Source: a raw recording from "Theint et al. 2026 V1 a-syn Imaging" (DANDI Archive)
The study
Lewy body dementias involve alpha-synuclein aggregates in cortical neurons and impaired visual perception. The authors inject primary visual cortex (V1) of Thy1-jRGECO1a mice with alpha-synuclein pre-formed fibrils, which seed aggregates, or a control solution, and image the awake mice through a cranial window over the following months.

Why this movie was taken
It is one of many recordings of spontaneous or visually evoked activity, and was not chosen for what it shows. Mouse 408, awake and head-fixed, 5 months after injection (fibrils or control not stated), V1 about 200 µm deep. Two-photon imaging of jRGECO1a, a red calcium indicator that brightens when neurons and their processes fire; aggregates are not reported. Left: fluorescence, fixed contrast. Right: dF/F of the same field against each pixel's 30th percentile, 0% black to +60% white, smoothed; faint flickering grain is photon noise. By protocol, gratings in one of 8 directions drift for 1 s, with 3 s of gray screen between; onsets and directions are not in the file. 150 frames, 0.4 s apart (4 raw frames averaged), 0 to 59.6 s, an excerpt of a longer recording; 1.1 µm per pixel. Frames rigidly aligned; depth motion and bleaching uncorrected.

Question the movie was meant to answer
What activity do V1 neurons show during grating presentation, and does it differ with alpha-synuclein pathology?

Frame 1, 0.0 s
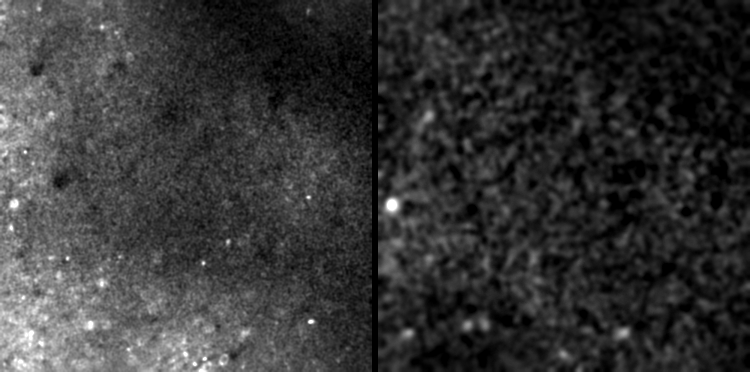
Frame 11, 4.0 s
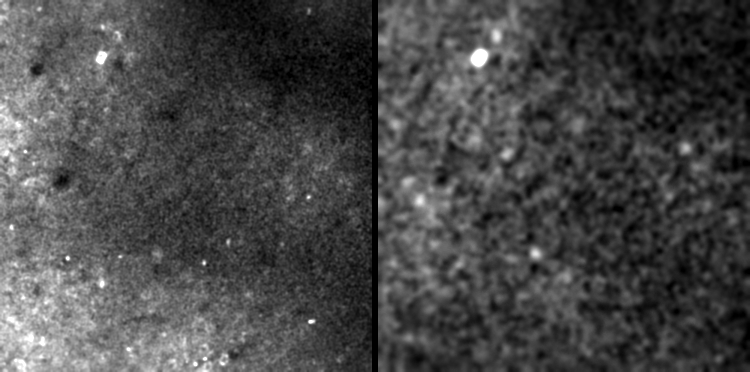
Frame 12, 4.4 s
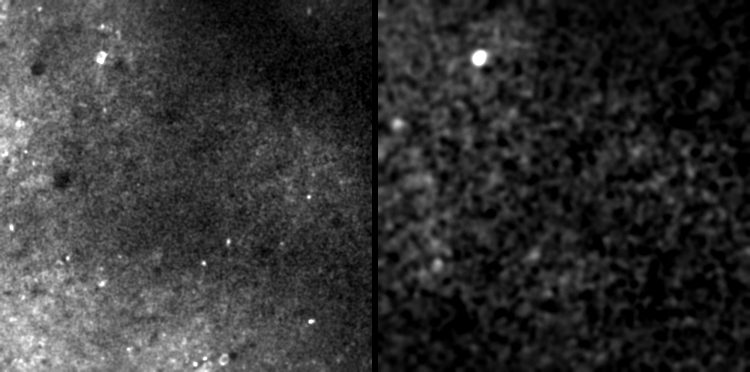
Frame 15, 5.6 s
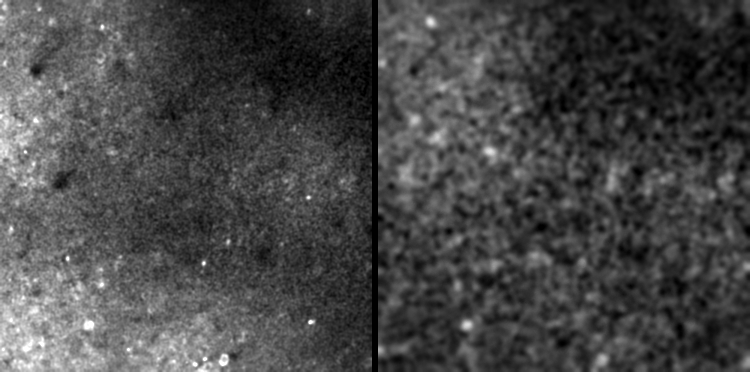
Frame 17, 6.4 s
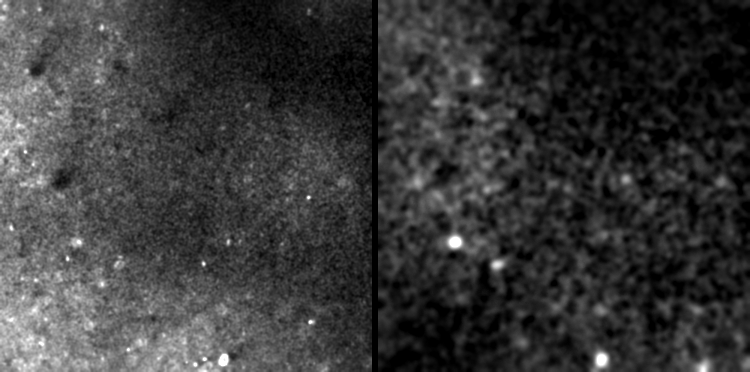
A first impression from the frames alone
Somatic firing keeps the 4 s stimulus rhythm while the neuropil does not. From the earlier measurement in the summary: active somata are about 2.8 times more frequent at one phase of the 4 s cycle, while neuropil rises are not clearly locked. Seen: neuropil peaks are irregularly spaced (for example 34.4, 37.6, 43.2 and 46.8 s). Established: V1 neuropil usually follows gratings more reliably than single somata, so this is reversed from expectation. Inference: internal or arousal input may dominate axons and dendrites at this depth while a few somata still follow the stimulus, or depth motion may add non-neural fluctuation that masks a visual component. If biological, a mismatch between input and output would be relevant to synaptic pathology.

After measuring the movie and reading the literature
Neuropil's stimulus rhythm was hidden, not missing
In this recording of one mouse's visual cortex, the diffuse signal around the cell bodies seemed to ignore the 4-second stimulus rhythm that the cell bodies follow, but comparing regions of the image reveals the rhythm, which in the overall average was weak, partly cancelled and buried under larger shared fluctuations.

What could not be tested comes first: stimulus onsets, running, pupil, depth and treatment group are all missing, and the source paper could not be opened. Nothing here can be tied to alpha-synuclein.

The first reader saw somata keeping the 4 s rhythm while neuropil did not. The somatic half holds. Among 159 soma-sized sites the number active varies three-fold over the cycle (null 95th percentile 2.2), 4.0 s is the best of 57 periods, and a quiet stretch of about 1.2 s appears in 14 of 15 cycles.

The neuropil half holds only for the field average (p=0.09). Comparing regions reveals the rhythm: the second spatial mode of the neuropil is 58% explained by the 4 s cycle. The lower left falls while the right and top rise by 2-4%, within one frame and for three frames. Odd-cycle and even-cycle maps agree (r=0.91), and the contrast is positive in 7 of 7 held-out cycles.

Why did the average miss it? I first thought that opposite regions cancel. On re-check cancellation removes only 19% of the 4 s amplitude, and the falling region alone does not lock until the shared signal is removed (p=0.11). The larger cause is that the average response is weak (1.1%, against 2.5-4.9% in the other grating movies) under a shared fluctuation of about 3%. The comparison was also unequal: somata are judged against their surround, which removes the shared part. Left raw, somatic locking weakens too. Averaging over the field therefore produced the apparent absence; the excerpt covers only 15 cycles.

Regional maps repeat between odd and even cycles in 4 of 4 grating movies and 0 of 2 black-screen movies; opposite signs appear in 2 of 4. The claimed dissociation appears in 1 of 4.

Motion proxies explain 6% of the regional mode, but some local image-similarity measures are marginally locked and fine structure on the right does not brighten with the step. Tilt and a small contribution of stray monitor light therefore remain possible, although light alone cannot darken the brightest regions. That the signal is mainly neural is likely, not shown; retinotopy or surround suppression as the cause of its sign is a guess.

The nearest opened paper, PMC5519560, reports strong, reliable neuropil responses to gratings with a large coherent fluctuation. This movie fits that picture. What is left over is the regional sign difference, and a hint that somata quieten where neuropil rises, which fades for raw events.

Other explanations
1) Real input-output dissociation (first reader): not supported, since regional neuropil locks and the pattern is in 1 of 4 grating movies. The average response is nevertheless genuinely weaker here than in the other three, and a dominant internal or arousal fluctuation in neuropil cannot be excluded. As stated, about 0.1.
2) Depth motion or tilt. Proxies explain 12% of the common mode and 6% of PC2, and PC2 still locks (52%, rank 1); puncta do not lock (p=0.46). Against me: whole-image similarity is marginal (p=0.035), lower-left similarity p=0.014 (rank 8) and top gain p=0.034 (rank 8), though lower-left and right gain do not lock (p=0.22, 0.61). Image-only proxies cannot exclude tilt. About 0.1.
3) Monitor light in the detector: cannot explain the darkening of the brightest bins (-4.8 raw units) while the dimmest gain 1.7-1.9. It could contribute to the rise: dim dark-vessel pixels also rise by about 2 units, and fine-structure gain on the right does not rise with the step, as added haze would give. Sole cause 0.05; contributor 0.25.
4) Haemodynamic darkening: the step completes within one 0.4 s frame, faster than expected (established knowledge). About 0.05.
5) Soma lock from background subtraction: shifting the window by ±4 raw units barely changes counts, and >20% raw events lock. Against: the raw mean does not lock. About 0.08.

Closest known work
Nearest, opened: PMC5519560 (passages): mouse V1 layer 2/3 neuropil responses to moving gratings are strong, more reliable than somata (Fano factors 5-20 times smaller) and noise is coherent across at least 200 µm. Same: strong grating response and a large coherent fluctuation in neuropil. Differs: known onsets, OGB/GCaMP6s, no synuclein; the passages read do not describe opposite-sign regions. Left as new: only the sign difference between regions in this field, which is not established as neural.
PMC8643497 (opened by keyword): in vivo imaging of cortical synucleinopathy; neuropil subtracted as contamination, no neuropil response analysis in the passages returned.
PMC7092962 (abstract only): about half of mouse V1 neurons respond to gratings, more with depth.
PMC6181368 (abstract only): the Thy1-jRGECO1a line.

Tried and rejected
Cancellation between opposite regions as the main cause of the weak average: rejected on re-check, it costs 19% of the amplitude. Intensity intercept/slope split: its additive part was also 'significant' in a black-screen movie (p=0.001). Inferring onset from recording start: phases disagree across movies. Independent per-site shift null: ignores synchrony, gave p=0.047 and 0.059 for black-screen movies; replaced by within-cycle shifts and a period scan. Sign-aligned average (42%, rank 1): not used as evidence, because signs were chosen on the same data. Bright-minus-dim neuropil residual: also p=0.01 in black-screen rec_16236140, so not relied on.

